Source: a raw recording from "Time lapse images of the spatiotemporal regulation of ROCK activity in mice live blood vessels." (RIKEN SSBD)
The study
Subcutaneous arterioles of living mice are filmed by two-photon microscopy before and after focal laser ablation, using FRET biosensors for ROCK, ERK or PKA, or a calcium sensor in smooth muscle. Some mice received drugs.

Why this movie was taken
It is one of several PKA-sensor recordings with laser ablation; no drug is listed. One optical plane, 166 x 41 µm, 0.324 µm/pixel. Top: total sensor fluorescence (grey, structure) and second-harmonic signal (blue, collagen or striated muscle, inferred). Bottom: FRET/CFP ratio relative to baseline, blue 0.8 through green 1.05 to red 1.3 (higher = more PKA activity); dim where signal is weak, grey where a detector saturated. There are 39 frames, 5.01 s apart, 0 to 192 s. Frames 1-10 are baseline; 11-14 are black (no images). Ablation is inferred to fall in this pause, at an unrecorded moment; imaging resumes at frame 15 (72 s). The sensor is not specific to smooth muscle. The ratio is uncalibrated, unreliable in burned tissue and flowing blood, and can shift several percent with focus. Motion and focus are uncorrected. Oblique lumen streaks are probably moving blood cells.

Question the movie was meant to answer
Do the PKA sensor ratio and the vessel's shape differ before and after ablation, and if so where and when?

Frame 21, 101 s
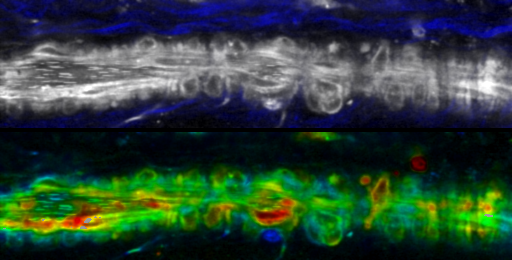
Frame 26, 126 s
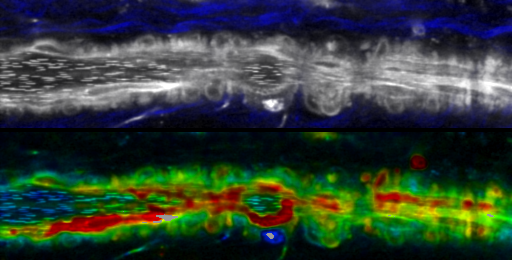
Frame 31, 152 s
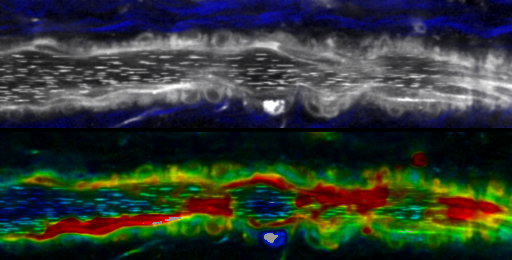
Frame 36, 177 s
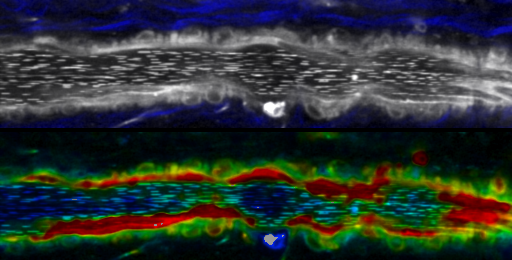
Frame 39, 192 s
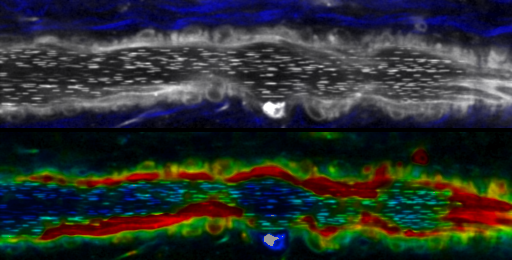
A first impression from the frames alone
Delayed, multi-site PKA ratio rise confined largely to the lining. Seen: at 71-76 s most of the wall reads near reference. From about 81 s the ratio climbs almost in parallel beside the burn and about 55 µm away, and it covers much of the inner wall by 126-131 s. Most rounded mural profiles stay near or only modestly above reference. A thin extravascular process below the wall stays low throughout, so a field-wide ratio drift is unlikely to explain the rise. Inference: endothelial cAMP/PKA rises after injury with a lag of tens of seconds, through a trigger that reaches distant cells nearly as fast as near ones, such as a blood-borne or conducted signal, or a change in shear or stretch. Limits: the moment of ablation is unseen, and focus shifts expose different amounts of lining.

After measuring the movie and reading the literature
Arteriole lining's PKA signal climbs, partly before injury
After a laser burn to a mouse arteriole, a PKA-activity signal in the vessel's inner lining, probably the endothelium, rises within about a minute while the outer wall changes little, but this was strong in only two of four vessels, and both were already rising slowly before the burn.

An arteriole wall has an inner endothelial lining and an outer sleeve of muscle. The reader saw the PKA signal climb in the lining after a burn. The climb is real in the pixels, but the cause is not established: no unablated vessel, PKA-dead sensor, z-stack or drug was available, and the counts weaken an injury-only reading.

After the pause, the inner layer rises in 21 of 22 wall segments here, 19 of 22 in 200706_07, 6 of 22 in 200707_02 and 0 of 22 in 200522_003. Before the pause it had already risen in 11, 11, 0 and 0. Strong responders were thus already drifting. The number of vessels is four, because segments share a vessel.

What is seen in this movie is clear. A crescent of lining beside the burn goes from 1.10 at 81 s to the display ceiling of 1.30 at 111 s. Lining about 60 µm to the left follows 5-10 s later, and the stretch between them later still, so this is no simple wave. The inner rise is more than twice the outer one in 18 of 22 segments.

Could processing have made it? Spatial smoothing blurs the layers and would weaken the contrast, not create it. The display clips at 1.30, hiding the true peak. One plane cannot follow every cell, and focus enlarges the red area late on; yet lining in view at 71 s reads near 1.0. Brightness changes do not predict the post-pause rise, although dimming does correlate with the baseline rise (r = -0.40), so photophysics may contribute there.

Other results count against the reader. The lining next to the future burn rose from 1.00 to 1.26 before ablation, almost as fast as the crescent did afterwards. The signal was low again after the imaging gap, which scanning light acting on endothelium could explain. The thin process used as a control drifts up, and some mural cells end high. In favour of an added injury effect, the left lining rises about four times faster after the pause than before.

Restored flow is not the sole trigger: 13 of 16 segments with a detected opening rise first, firmest on the right, where 1.15 is passed near 110 s and opening comes at 145-155 s. But 200706_07 stays narrow while red, so a role in reopening is speculation.

The source paper was not found. The nearest work opened is a review of PKA imaging in platelets and tumour endothelium. What may be new is the lining-restricted, multi-site time course around an arteriolar burn.

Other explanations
1) Scanning light, surgery or anaesthesia raises endothelial cAMP/PKA whatever the burn. For: baseline rise in 11 of 22 segments in both strongly responding vessels, 0 of 22 in the other two; the main movie is low again after the imaging gap and rises once more. Against: similar scanning gave no baseline rise in 2 of 4 vessels; 200706_07 shows no clear reset (p97 1.30 to 1.23); left lining is about four times faster after the pause. About 0.3.
2) Sensor photophysics or release from saturation. For: both runs begin bright and saturated; baseline r = -0.40. Against: outer wall barely moves, crescent unsaturated, post-pause r = 0.00. About 0.1 as main cause; may inflate the baseline rise.
3) Focus or single-plane excerpting: lining already high but out of plane. Against: wall lining in the 71 s plane reads about 1.0 and the rise is gradual in frames 17-26. About 0.1 as main cause; it does enlarge the red area late on.
4) Shear from restored flow: possible in the left arm, where opening nearly coincides; contradicted on the right.
5) pH or chloride effects on YFP: acid would normally lower the ratio (established knowledge); untested.

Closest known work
Nearest opened: PMC7383902 (review). Same: PKA FRET mice, two-photon, vessels; PKA activated in platelets during thrombus formation, lower in tumour than normal endothelium, lowered by VEGF in endothelium. Differs: no arteriole burn or spasm and no lining-selective rise in the passages read; the primary papers it cites were not opened. Left as possibly new: the lining-restricted, multi-site time course around an arteriolar burn.
PMC10945702 (opened): PGE2-driven radial spread of PKA activation in cell sheets and mouse epidermis, AKAR3EV, 840 nm. Same sensor family and a diffusible route to PKA; differs in tissue, spontaneous origin and radial pattern.
PMC11496778 (search opening only): PGE2 from one cell read as PKA activation; culture.
PMC6562810 (search opening only): shear activates endothelial eNOS via kinases including PKA; culture.
PMC13616743, PMC4196583 (openings only): arteriolar cGMP FRET in vivo; different messenger.

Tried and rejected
The thin process as drift control: dim and rising. Automatic opening times: several columns false-triggered; a stricter version still false-triggers at x 312 and is threshold-dependent. Field-wide median ratio: mixes lining, lumen and muscle. An inside-to-outside wave in the onset map: not claimed, because dilation moves lining outward. The inner-layer maximum in a check is a maximum statistic and mixes layers when the vessel is seen face-on, so per-segment counts are supportive, not independent. Cell tracking across the pause: not attempted, since plane and shape change too much. Literature: 10 searches.

